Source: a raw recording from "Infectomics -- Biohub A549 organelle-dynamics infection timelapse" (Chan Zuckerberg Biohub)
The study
Live A549 human lung adenocarcinoma cells carrying fluorescent reporters were imaged in 3D over time on Mantis, a correlative label-free and light-sheet microscope, in three conditions: uninfected (no virus or vehicle), dengue virus at MOI 5 and Zika virus at MOI 5. 81 fields were filmed per condition, one well each.

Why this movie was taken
It is one Zika field (well B4) of that collection, made to record cell and organelle dynamics during infection; it was not chosen for what it shows and may be uneventful. Left: fluorescence, green = CAAX-mScarlet (plasma membrane), magenta = H2B-IFP (nucleus). Right: label-free phase of the same field, one plane. No channel reports which cells are infected. 11 frames, 120 min apart, 5 h to 25 h after infection (taking the archive's 'hours post perturbation' as the first frame); 0.260 µm per pixel. Fluorescence is a projection that may not span the cells' whole depth, reduced in size, at gamma 0.7 with fixed contrast; the brightest parts can saturate. Bleaching, drift and focus are uncorrected. Fields of one well can overlap, so they are not independent replicates.

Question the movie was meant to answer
Do the shape, membrane, nuclei, number or behaviour of A549 cells change between 5 and 25 h after Zika virus is added, and if so, how and when?

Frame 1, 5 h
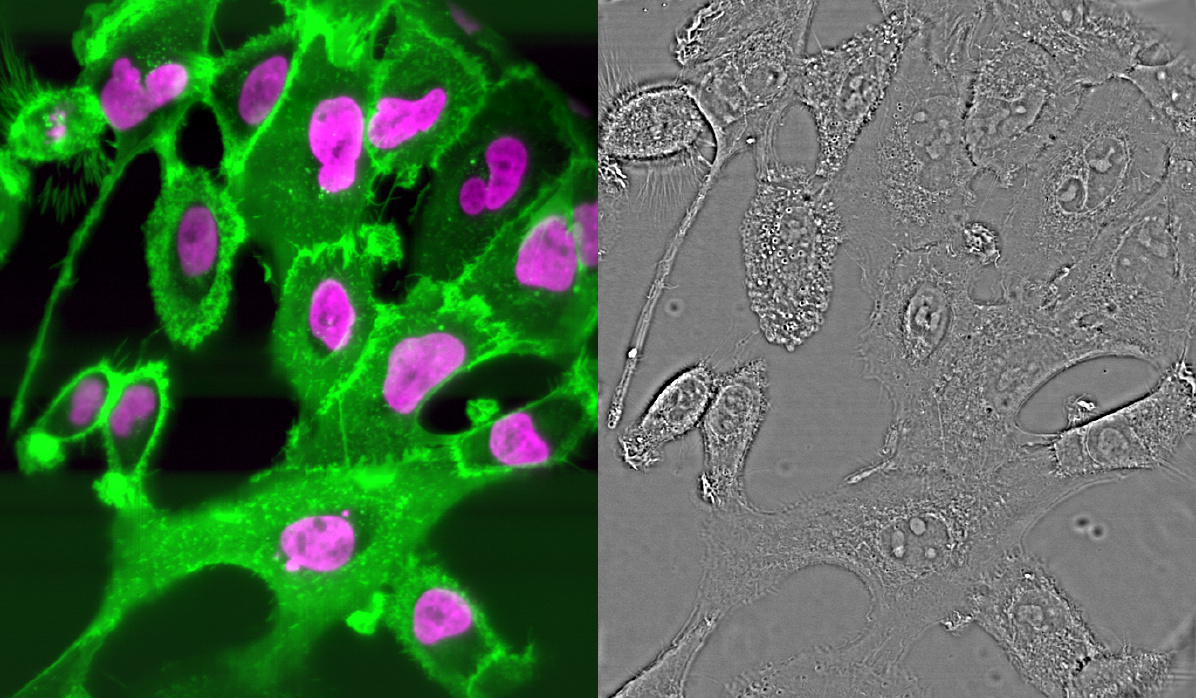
These A549 cells are lung carcinoma epithelium. CAAX-mScarlet, held in the inner leaflet by its lipid tail, outlines their plasma membrane, and H2B-IFP reports their chromatin. Cortical actin and adhesions normally keep such cells spread, crawling and dividing. Zika virus enters by endocytosis and, in other work, translates and replicates its RNA on remodelled ER near the nucleus, with progeny release and cell damage mostly later. At 5 h an infected cell would probably still be early in that cycle, and nothing here shows which cells are infected.

Most cells look viable and adherent: they form a loose, thin sheet with membrane-rich borders, and phase shows distinct nucleoli. Several nuclei are lobed or indented, and the large lower cell carries small chromatin bodies beside its nucleus. Such irregularity is common in aneuploid carcinoma lines, so it serves as baseline rather than evidence of infection. One elongated cell has a densely ruffled or microvillous surface and many phase granules. Another trails a long, thin process, and two small cells lie pressed together, possibly recent sisters.

The exception is a compact cell at the sheet's edge, fringed by retraction fibres, with only small, patchy H2B signal. It may be in mitosis or dying; its next state should help decide.

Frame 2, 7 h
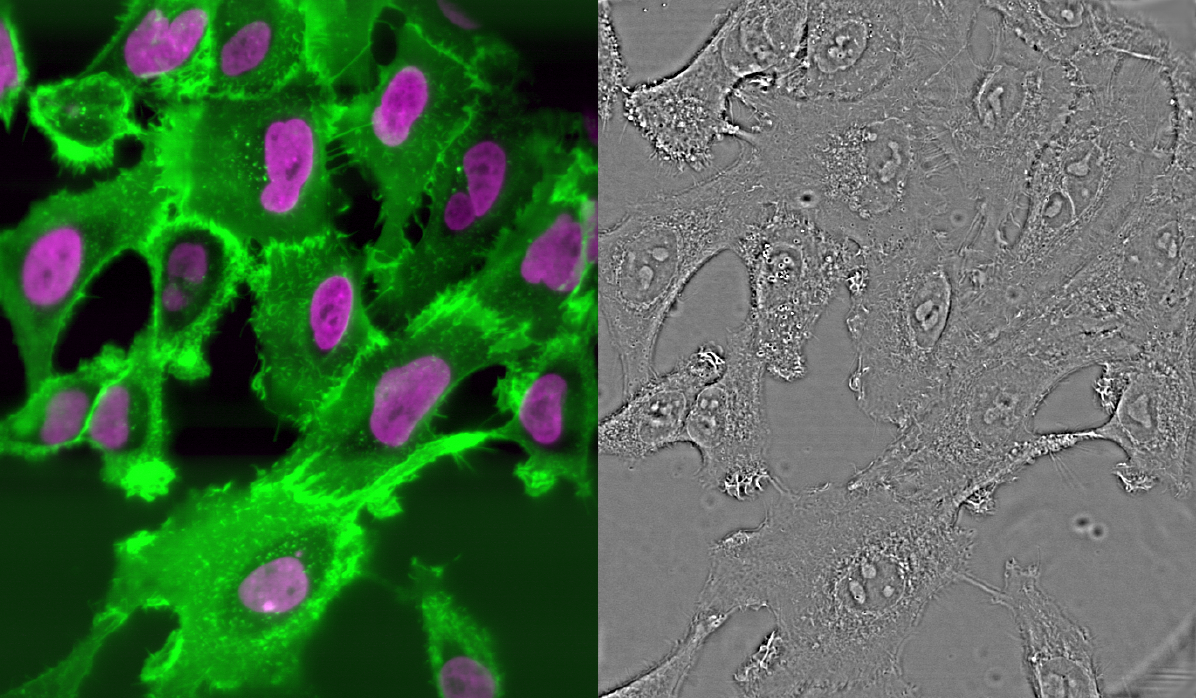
The sheet stays adherent and is remodelling by migration: neighbouring nuclei shift in different directions while others barely move, so drift alone cannot explain it. Probably through Rac-driven actin assembly at leading edges and myosin pulling up the rear, the large lower cell has withdrawn some of its contact with the sheet and now ruffles along its margin. The cell beside it has moved away, leaving a thin tether. The long trailing process has gone, and a broad cell has spread into that area, probably from outside the field. The paired small cells have flattened but keep their shared border.

The compact edge cell has re-spread with ruffles yet still shows little H2B. With no clear daughter pair, mitosis looks less likely; it may have a damaged nucleus or weak reporter expression.

The granular cell is the one to watch: its nucleus, previously one oval, is now dimmer and divided into two lobes or bodies beside phase vacuoles. Deformation by vacuoles or early nuclear damage could explain this, and neither identifies infection.

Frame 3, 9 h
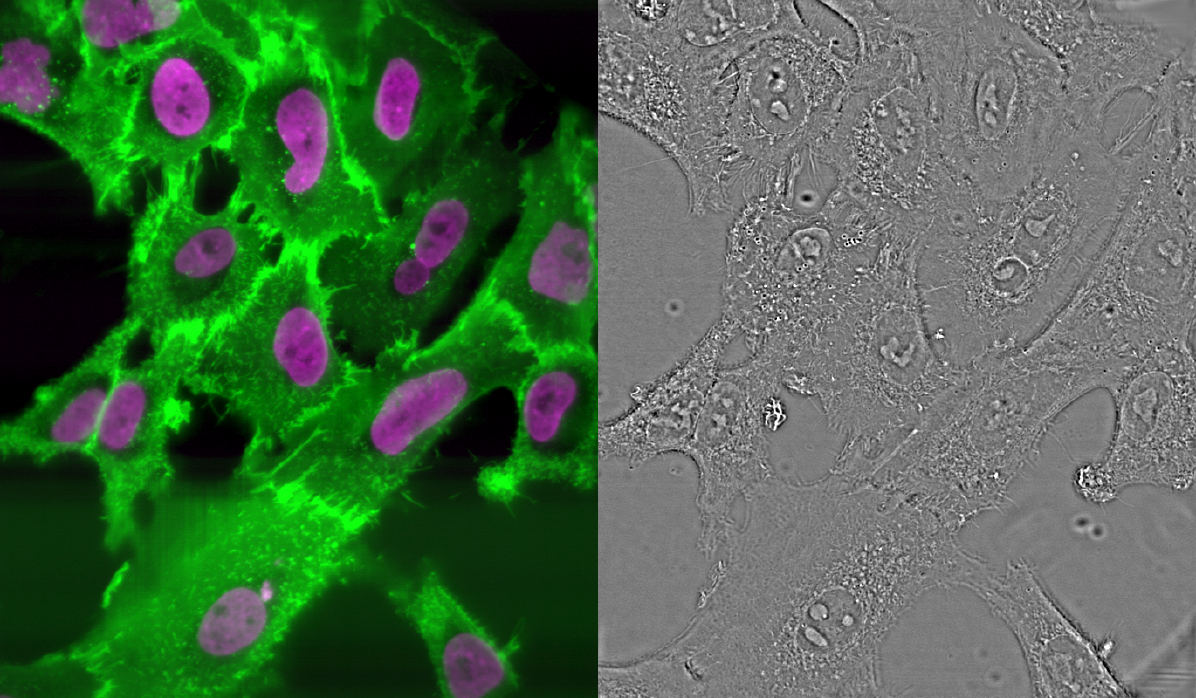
The sheet is closing ranks: cells migrate together and re-form contacts, and no cell shows a clear cytopathic change. The granular cell has flattened against its neighbours, probably as actin-driven protrusions found new adhesion and its cortex relaxed. If this is the same cell, as its dim H2B and nearby phase vacuoles suggest, its nucleus is again a single oval. My suggestion of early nuclear damage now looks less likely than reversible indentation or folding.

The large lower cell has also reversed its withdrawal, spreading broadly and widening its contact with the neighbour it had been tethered to. A small H2B-positive body now projects from its nucleus, consistent with a nuclear bud or micronucleus like those present at 5 h.

The spread cell at the left edge is gone from its place, leaving a clean gap without obvious debris, so migration is likelier than lysis. The H2B-poor edge cell can no longer be identified with confidence, leaving its fate unresolved. The paired cells keep their shared border.

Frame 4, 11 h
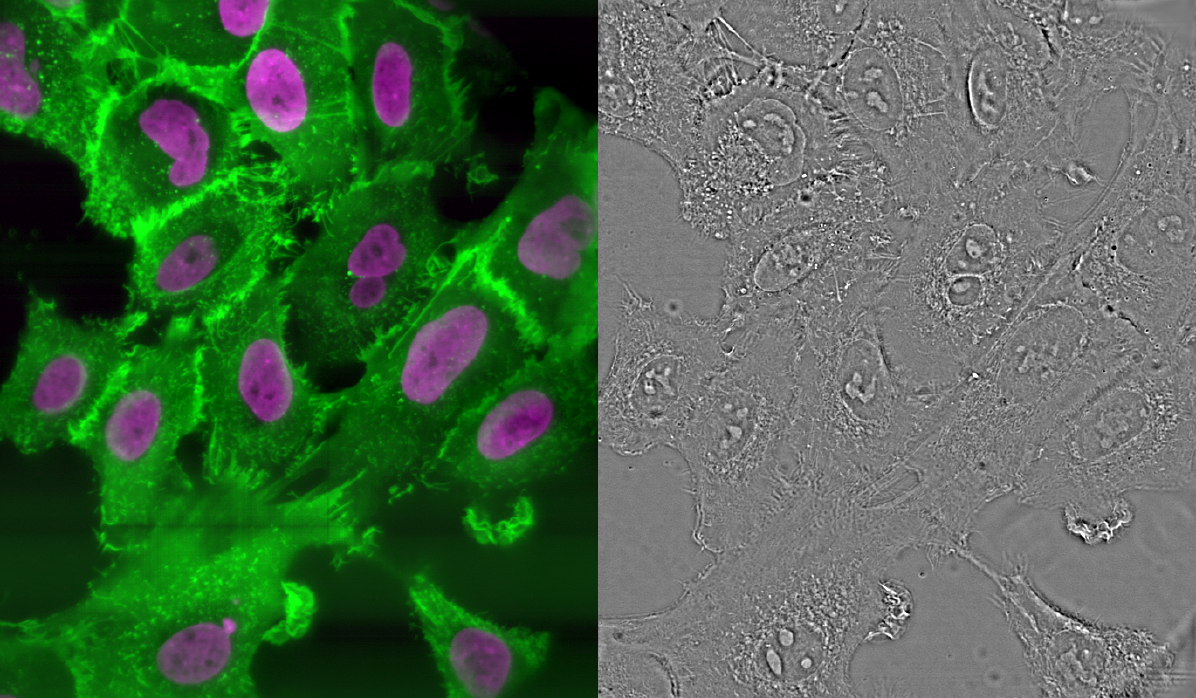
The sheet keeps closing its gaps by coordinated spreading and neighbour exchange, with no visible division, rounding or lysis. The cell beside the right-hand gap has spread against its neighbour, probably by Rac-driven lamellipodial growth and new adhesions. It and the large lower cell each carry a curled, CAAX-rich membrane fold at the free margin, probably a lifted ruffle where protrusion outran adhesion. The paired cells have moved their nuclei apart and spread but still touch, as expected of sisters resuming migration. Near the top, the cell with the indented nucleus and an oval-nucleus neighbour seem to have swapped places.

A central cell keeps one large and one small chromatin body, as it has since 5 h; phase shows a distinct outline and nucleolus in each. This persistence suggests a stable multilobed or binucleate state rather than nuclear fragmentation. It is not the granular cell whose nucleus looked two-lobed at 7 h, because both were in view then. The granular cell, still recognisable by its dim H2B, keeps the single oval nucleus it had at 9 h, so that earlier deformation was reversible. The lower cell's nuclear bud also persists. None of this identifies infection.

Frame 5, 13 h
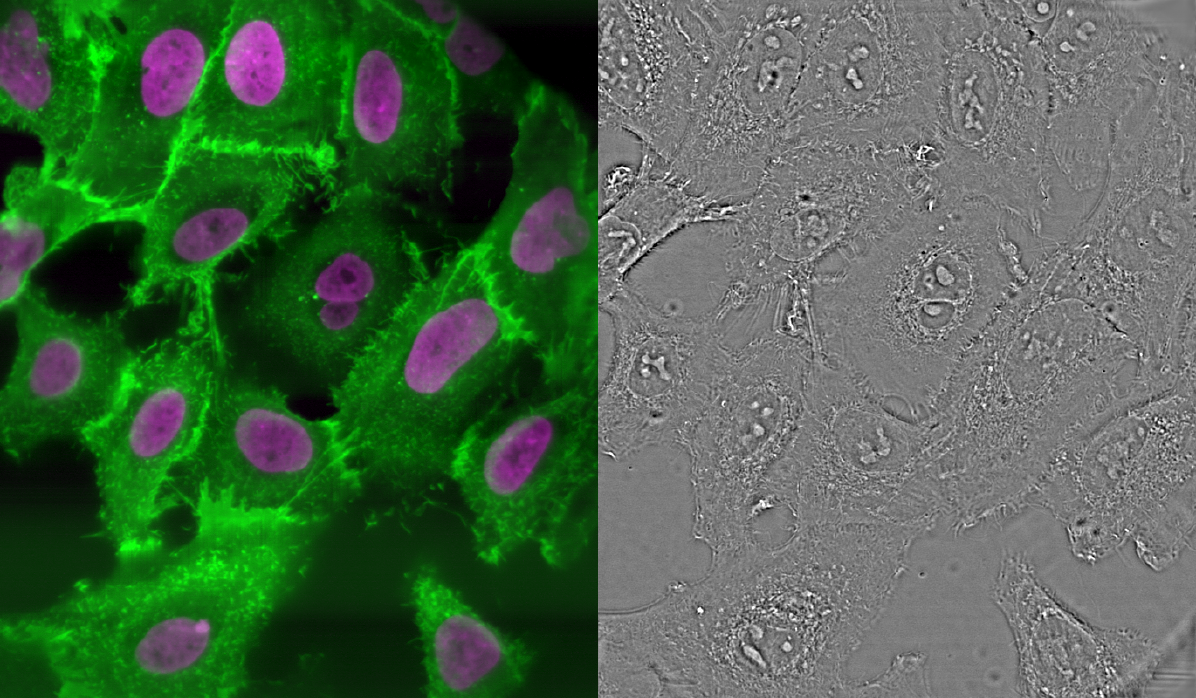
The sheet is reshuffling, with some contacts closing while others pull apart, as actin protrusion, contractility and adhesion compete. The lobed-nucleus cell has probably stayed near the top, where a nucleus with comparable H2B is now oval with one small notch; if so, its lobing is reversible deformation. A different cell has probably come in at the left edge, since its indented nucleus carries about a third less H2B than the lobed one did. It is thick and phase-bright, stays joined to the sheet by a membrane-rich arm, and has a taut concave margin, suggesting myosin tension between its adhesions. Movement of the lobed-nucleus cell to this edge remains possible.

An oval-nucleus cell has moved down against the large lower cell, forming a fringed border, while a neighbour, the formerly granular cell with dim H2B, leaves narrow tethers across the space behind it. The paired cells' nuclei lie farther apart. The curled folds at 11 h have flattened or been withdrawn, supporting transient ruffles rather than lasting injury.

The central cell keeps both chromatin bodies, strengthening the case for a stable binucleate or multilobed state, and the lower cell's nuclear bud persists. No division or lysis is visible, and none of this identifies infection.

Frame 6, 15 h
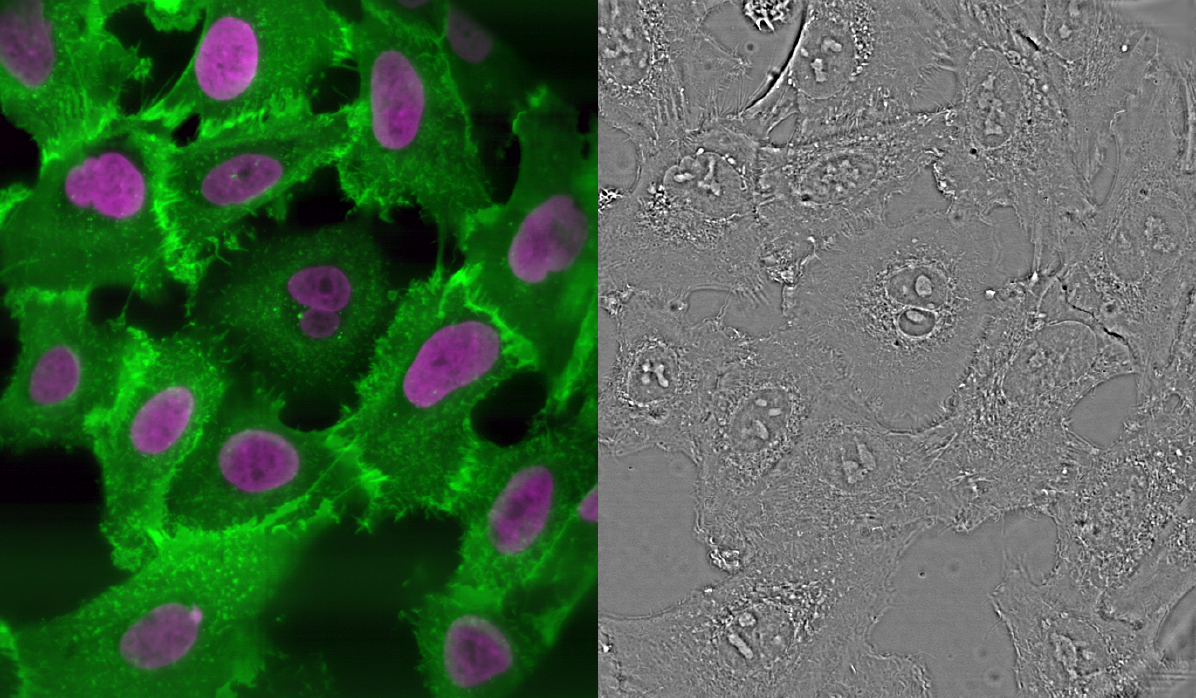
The sheet keeps trading neighbours, closing one gap while opening others. A lobed-nucleus cell now fills the space at the left and shares a ruffled border with the dim oval-nucleus cell, which has moved up and withdrawn its thick tethers. It is probably the cell whose notched nucleus lay near the top at 13 h: that nucleus has gone from its place, and the lobed one, about 34 µm away, has nearly the same H2B and area. Its nucleus has therefore probably folded while the cell spread into the gap, as a soft nucleus can when the cytoskeleton pulls on it. The dimmer, contracted cell at the left edge has largely left view. At the lower right, a cell moves down into contact with the separate corner cell, opening a gap behind it, while another nucleus enters at the edge.

The move leaves a gap below a compact, phase-granular, CAAX-rich body cut off by the top of the frame. This could be a cell rounding or blebbing or a lifted ruffle; no H2B is visible there to decide.

The central cell keeps both chromatin bodies and stays well spread, arguing against progressive fragmentation. The lower cell's bud persists. None of this identifies infection.

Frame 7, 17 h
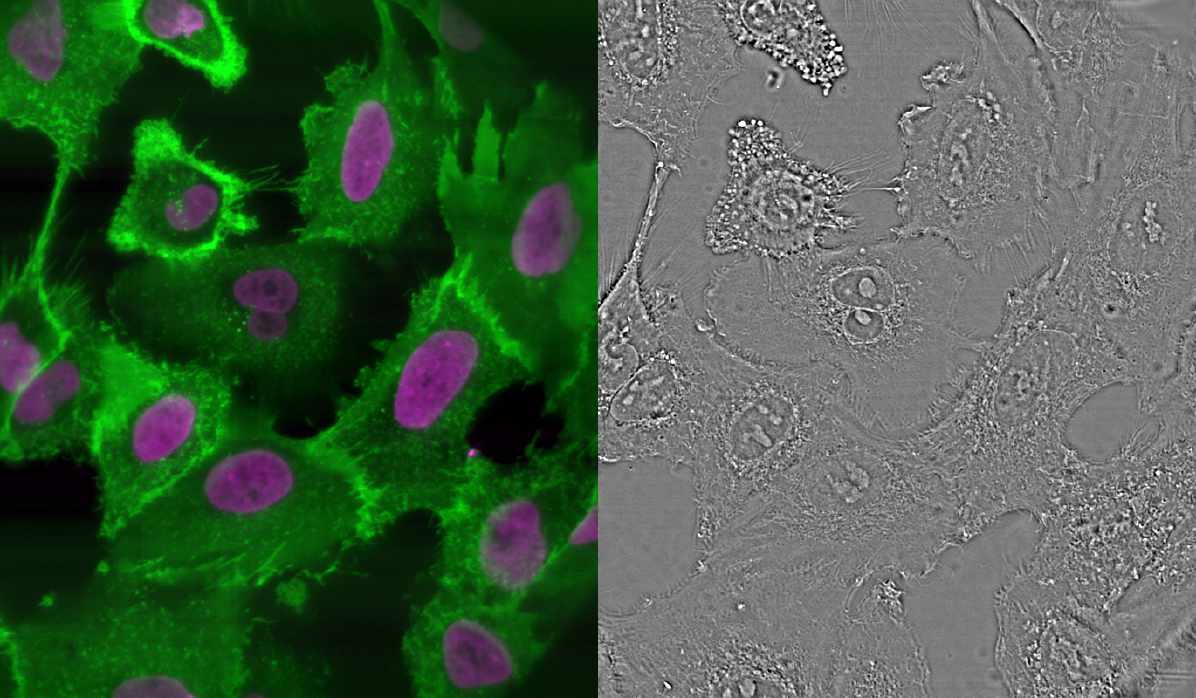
The upper part of the sheet has come apart: two cells there are now compact, and a lobed-nucleus cell, probably the one that filled this space at 15 h, lies against the small-nucleus cell at the left edge. A long membrane tether to the upper-left cell suggests myosin-driven retraction outpaced release of their contact.

One compact cell is probably the former oval-nucleus cell, given its dim H2B. It has a densely folded or blebbed margin, retraction fibres and a kidney-shaped nucleus curved around CAAX-rich puncta, perhaps endosomes or Golgi. In other work, flavivirus-remodelled ER can indent nuclei, but contraction alone could do this. Its nucleus is intact and uncondensed, so neither death nor mitosis is shown.

The other, at the top, has irregular H2B and could be the 15 h granular body or the contracted top neighbour. The binucleate or multilobed central cell spreads into vacated space, while the large lower cell moves partly out of view. A tiny H2B-positive speck by the right-hand gap has no clear source.

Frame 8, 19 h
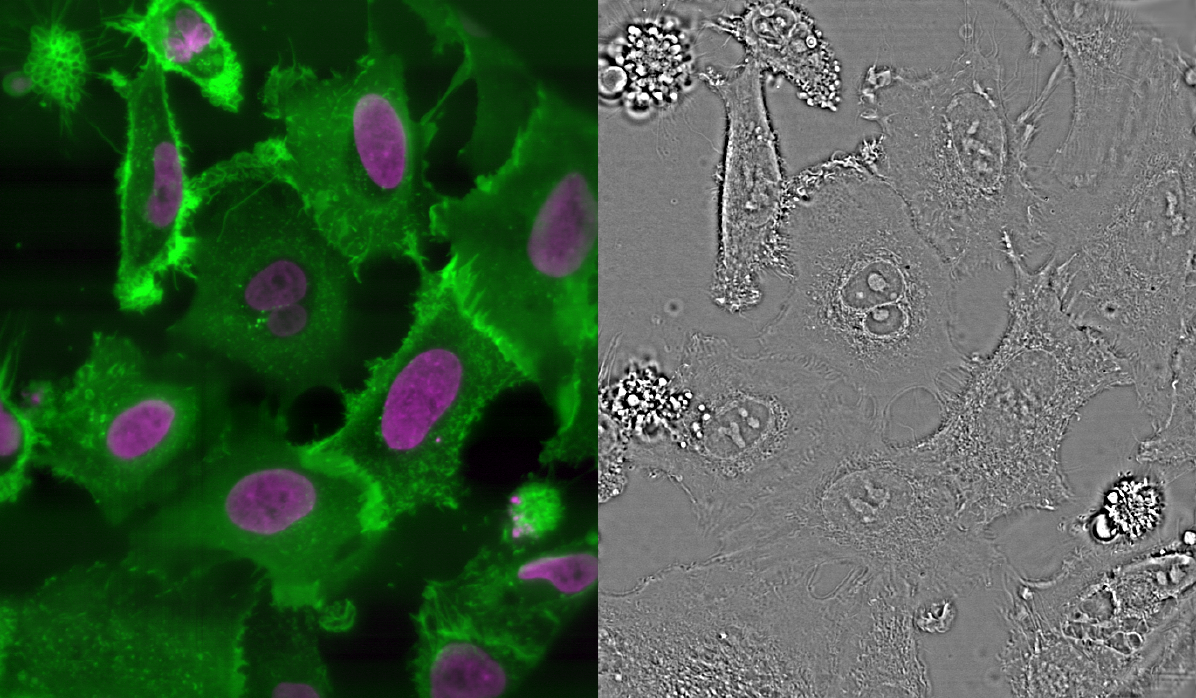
Cell death now seems to be under way: three shrunken, blebbed bodies have appeared within one interval. The one at the left carries H2B fragments where the small-nucleus cell, its nucleus already constricted at 17 h, had lain; the brighter nucleus beside it, probably the lobed-nucleus cell's, survives at the edge. The lower-right body has scattered H2B fragments where a spread cell was. This pattern suggests apoptosis, in which caspases activate ROCK-driven blebbing and chromatin breaks up. The upper-left cell has also been replaced by a blebbed body with long retraction fibres and a faintly H2B-positive vesicle, though its nucleus may lie outside the projected depth. In other work Zika kills A549 cells by apoptosis that is moderate and late, after peak progeny release and around 48 h in one isolate (PMC6912272), so this would be early; bystander death, stress or turnover also fit.

Neighbouring cells survive. The compact cell with the kidney-shaped nucleus has probably stretched into a spindle, its nucleus elongating intact, so its contraction did not lead to death by now. The binucleate or multilobed cell spreads upward, keeping both chromatin bodies. At lower right, phase vacuoles surround a thin, curved nucleus, probably squeezed by them; this cell is worth following for stress.

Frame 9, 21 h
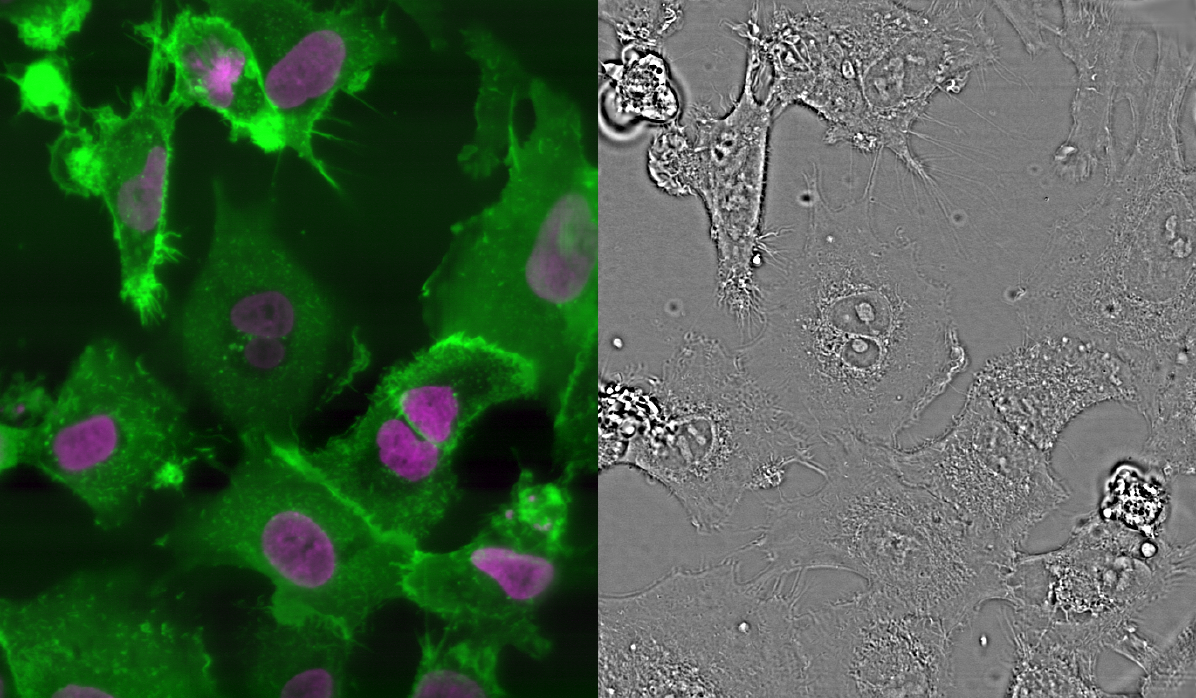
The first probable division of the movie seems to have happened in this interval. Where one large oval nucleus lay in the cell by the right-hand gap, two smaller nuclei of similar H2B signal now face each other across a narrow cleft. A cell can round up, divide and re-spread within two hours, so mitosis would have been missed between frames. Whether cytokinesis is complete is unclear; a binucleate cell, or less likely a deeply cleft nucleus, remains possible. If this is a division, cycling continues beside dying cells, which says nothing about that cell's infection.

The upper-left blebbed body has collapsed into a compact, CAAX-rich remnant, supporting death there. The oval-nucleus cell above has retracted upward against the top cell, leaving long fibres. The binucleate or multilobed cell keeps both chromatin bodies.

The spindle cell survives with a broader, lobed nucleus and a ruffled or blebbed body at its side, either its own or debris. The vacuolated cell's nucleus has thickened intact, arguing against irreversible collapse. The top cell's H2B is unevenly bright, perhaps from folding or early condensation.

